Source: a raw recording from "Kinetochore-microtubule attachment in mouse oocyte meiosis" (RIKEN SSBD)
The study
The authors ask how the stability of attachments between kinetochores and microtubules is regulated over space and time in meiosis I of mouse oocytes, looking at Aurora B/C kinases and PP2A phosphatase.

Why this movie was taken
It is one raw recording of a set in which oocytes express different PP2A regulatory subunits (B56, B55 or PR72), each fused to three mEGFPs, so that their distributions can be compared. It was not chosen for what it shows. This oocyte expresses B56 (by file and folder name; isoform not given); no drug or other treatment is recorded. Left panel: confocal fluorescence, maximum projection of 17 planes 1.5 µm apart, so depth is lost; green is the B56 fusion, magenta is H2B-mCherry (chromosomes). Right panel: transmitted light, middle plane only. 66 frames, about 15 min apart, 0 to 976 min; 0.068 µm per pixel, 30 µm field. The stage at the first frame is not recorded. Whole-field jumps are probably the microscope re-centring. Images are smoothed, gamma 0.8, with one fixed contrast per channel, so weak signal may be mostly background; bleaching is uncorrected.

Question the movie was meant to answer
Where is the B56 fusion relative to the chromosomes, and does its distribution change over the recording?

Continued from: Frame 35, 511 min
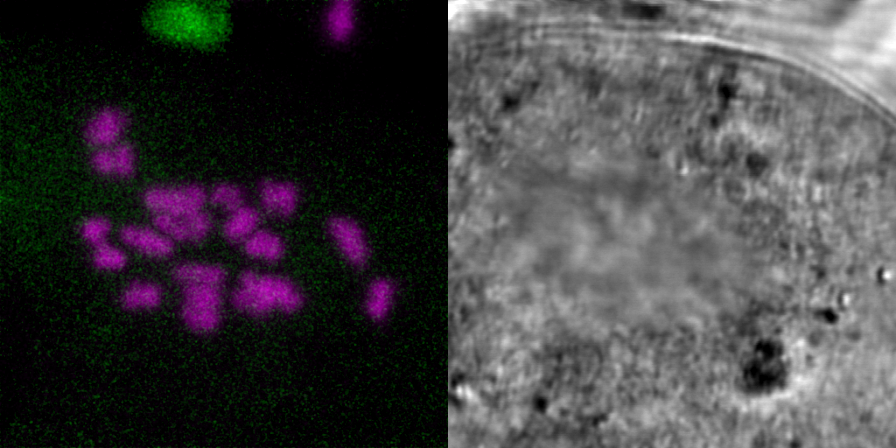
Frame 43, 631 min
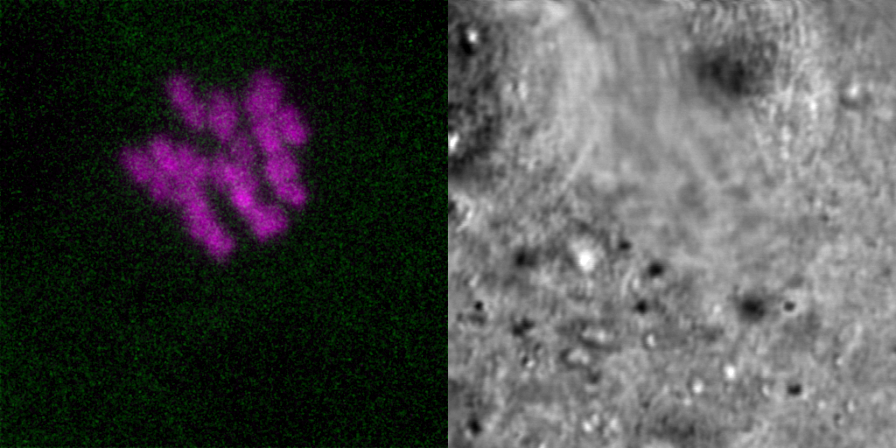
The oocyte is gathering its scattered dyads and aligning them on a meiosis II spindle. By 556 min most had drawn into one group with a straggler. After repeated rearrangement, the group at 631 min is about 12 µm across, with many bodies parallel along one oblique axis and faint striations in the adjoining smooth zone. Microtubules are therefore probably ordering again, but there is no tight plate. Some bodies look 5-6 µm long, perhaps dyads lying end to end.

At 556-586 min several H2B-labelled bodies lay in granular cytoplasm pressed against the oocyte, with no visible zona between. That cytoplasm contains B56-3mEGFP at about the oocyte's level. This is probably the first polar body, with its own scattered chromosomes.

B56 is starting to concentrate where the chromosomes are. At 556-616 min it was only marginally higher there than beside them, but by 631 min its diffuse signal peaks over the group and follows the chromatin outline more closely. There are still no discrete foci and no pole streak. This was not seen on the meiosis I bivalents, although H2B was then as bright or brighter, so spill-over from mCherry is an unlikely cause. General dimming elsewhere varies with field and depth.

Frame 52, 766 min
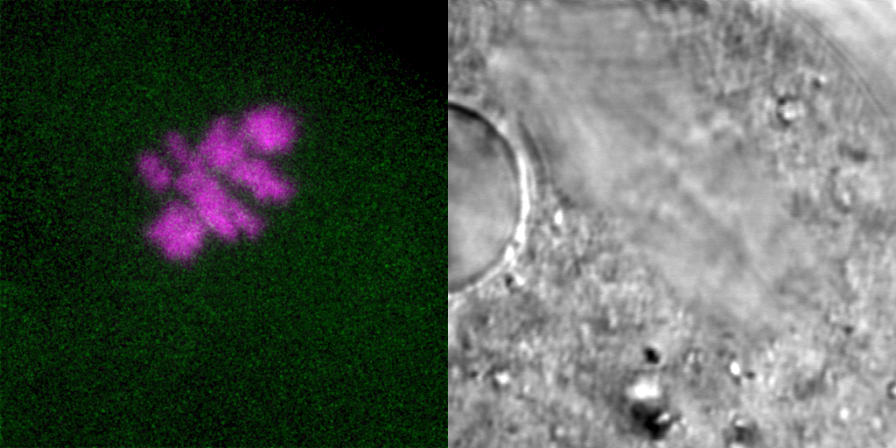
The oocyte has brought its chromosomes to a spindle equator. The group's depth along the axis narrowed from about 11 µm at 631 min to 7 µm at 691 min, while its length stayed near 12-13 µm. One straggler, still off the band at 676 min, was no longer separate by 691 min. Kinetochores had probably gained enough balanced microtubule pulling for congression, though attachments are not visible. At 766 min striations in the smooth zone follow the same axis as the parallel chromosomes. The band then persisted for 75 min without segregating, loosening somewhat by 766 min. A spindle near the oocyte margin, with half the earlier H2B, fits metaphase II, where mouse oocytes normally arrest through Emi2 blocking the APC/C.

B56-3mEGFP is now clearly enriched on the aligned chromosomes, whatever the general brightness: at 691-766 min its displayed signal there is about 40-70% above that just outside. It forms a continuous band rather than separable foci. Along the spindle axis the band is narrower than the chromatin, about 4 against 5 µm, so B56 may favour inner centromeres over outward-pointing arms. In other mouse oocytes Sgol2, the partner of PP2A in cohesin protection, lies between sister kinetochores at metaphase II (PMC8013787), a plausible anchor.

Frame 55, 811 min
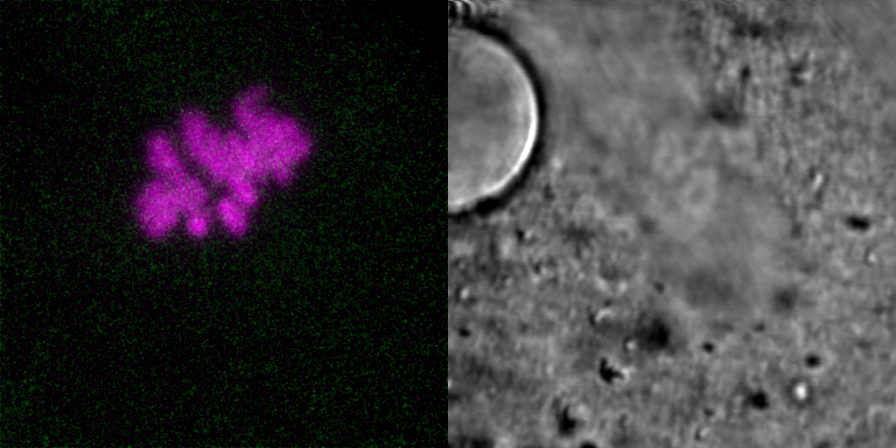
The oocyte is holding its chromosomes at the spindle equator without segregating them. The band is still about 12-13 µm long and 7-8 µm deep, much as it was at 691 min, so it has now persisted for about two hours. This fits metaphase II arrest, in which Emi2 normally restrains the APC/C.

Within the band, the chromosomes keep shifting. At 781 min they form short, parallel bodies across it, and by 811 min the gaps and projecting ends have rearranged, while none has left the group. Kinetochore microtubules are probably still growing and shrinking while opposing pulls keep the chromosomes near the equator, although slight spindle rocking would also alter the projected outline.

B56-3mEGFP stays concentrated on the chromosomes. Between 796 and 811 min the signal drops throughout the oocyte as the transmitted-light focus changes, so the drop gives no evidence of degradation. The chromosomal band remains the brightest B56 feature even then, at about twice the signal just beside it, so its contrast does not depend on the diffuse pool. No pole is marked.

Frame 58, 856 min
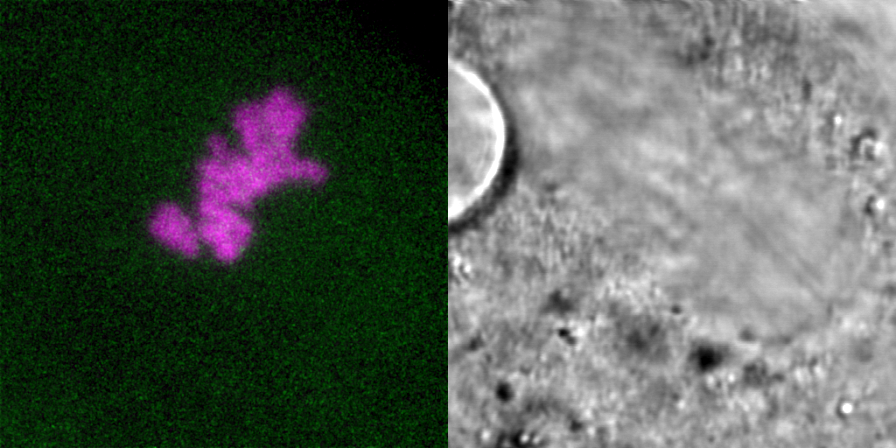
The oocyte first tightens its chromosomes at the spindle equator, then partly loses that order, without segregating them. Between 811 and 841 min the band narrows from about 7-8 to 5 µm along the spindle axis, still some 13 µm long, with fine striations running across it. Opposing kinetochore pulls were probably well balanced then.

By 856 min the band is bent and steeper. An oval chromatin body, about 4 µm long, barely touches one end, and a thin arm about 2.5 µm long projects from one face. The arm may be a chromosome drawn toward a pole or a trailing chromosome arm. Spindle rotation may explain the tilt, but less easily these new gaps and projections. Two sets are not visible, so this is not anaphase, and the loosening rests on a single frame.

B56-3mEGFP has risen again throughout the oocyte, supporting the view that the 811 min drop was not degradation. On the chromosomes it tightens with them: at 841 min it is a narrow stripe along the middle of the band, and at 856 min it bends with it. B56 is therefore carried with the chromosomes, probably near their centromeres. Discrete foci and pole signal remain unresolved.

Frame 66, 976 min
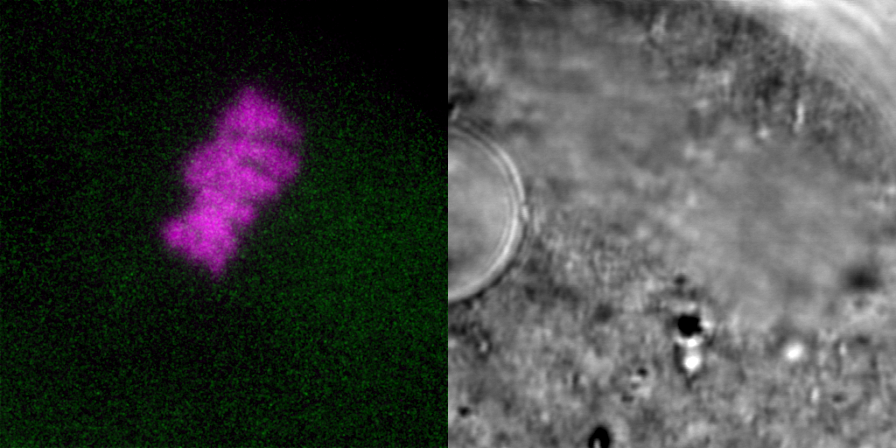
The oocyte has recovered the order it lost at 856 min and is again holding its chromosomes at the spindle equator. By 871 min short parallel bodies line the band, and by 901 min the oval body has merged with its end and the projecting arm is gone. The loosening was therefore a temporary excursion, probably corrected by kinetochore pulling, with some help from a changing view. To 976 min the band tilts and varies in depth, but stays roughly 12-13 µm long and 5-7 µm deep, inside the smooth spindle zone. No segregation has occurred in nearly five hours since 691 min, as expected for metaphase II arrest.

B56-3mEGFP remains on the aligned chromosomes to the end, at 976 min nearly twice the signal just beside them, while the diffuse pool fluctuates. A broader haze covers one half of the spindle zone from about 886 min, but it is too diffuse to call a pole. The chromosomal band stays slightly narrower than the chromatin, which would suit a pericentromeric pool that keeps sister centromeres protected during arrest, though without a centromere marker this is a guess. Across the recording, B56 thus changes place: near a pole in meiosis I, at the midzone in anaphase I and on chromosomes in meiosis II.

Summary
A mouse oocyte must pull on each chromosome from both sides; PP2A normally favours kinetochore attachment and Aurora B/C opposes it. Here the intact germinal vesicle at 0 min had most likely broken down by 15 min. Chromatin condensed into bivalents, which spread into an open ring by 135 min, as expected on a microtubule ball. From 165-195 min they lined up along an emerging spindle axis, but up to 390 min they remained spread over about 12-18 µm without forming a tight plate.

By 405 min H2B in view had fallen to about half and stayed there, so anaphase I very probably occurred, although both sets were never in view together. The retained set packed into a crescent, dispersed by 511 min, and polar body chromatin became visible outside. The chromosomes regrouped by 631 min, reached an equator by 691 min and stayed there to 976 min apart from brief loosening around 856 min, as expected for metaphase II arrest.

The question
B56's distribution changes clearly. It was excluded from the nucleus at 0 min, then slightly raised around the chromosomes. A streak across the axis, probably at a pole, was seen at 150-285 and 345-390 min; an opposite patch was too weak to secure a second pole. At 405 min B56 marked strands at the probable anaphase midzone, and from 435 min a bright ring, later a filled body, probably the midbody, between oocyte and polar body.

Meiosis I bivalents showed no detectable B56 foci. In meiosis II B56 built up on chromosomes: a hint at 631 min, a clear band from 691 min to the end, at up to about twice the adjacent signal. Changes in the diffuse pool cannot be separated from depth and field shifts.

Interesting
1. B56 is detected on chromosomes in meiosis II but not meiosis I, although H2B was as bright then, so spill-over is unlikely. The band is narrower than the chromatin (about 4 against 5 µm along the axis), suggesting a pericentromeric pool, perhaps held by Sgol2 (PMC8013787). I am confident of enrichment, not of the site. A B55 oocyte from this set shows none. A second B56 oocyte shows it too, and also kinetochore-like foci in meiosis I, so their absence here may reflect weak signal; a third shows little. Centromere and Sgol2 markers, and B56 mutants unable to bind it, would test this.

2. B56 probably follows the central spindle into the midbody. Similar bright bodies appear after anaphase I in two other B56 oocytes but not in the B55 one; MKLP1 behaves likewise (PMC10654508), and human B56-family subunits bind Cyk4 (PMC5586252). Tubulin and MKLP1 markers with whole-oocyte stacks would confirm it.

3. Bivalents lay parallel to the axis, some up to 8 µm long, for about three hours, then entered anaphase without a tight plate having been seen. They may have been under tension before balanced biorientation; overlap or an oblique view could mislead. Kinetochores in 3D would settle this, and uninjected controls would show whether added B56 delays congression.

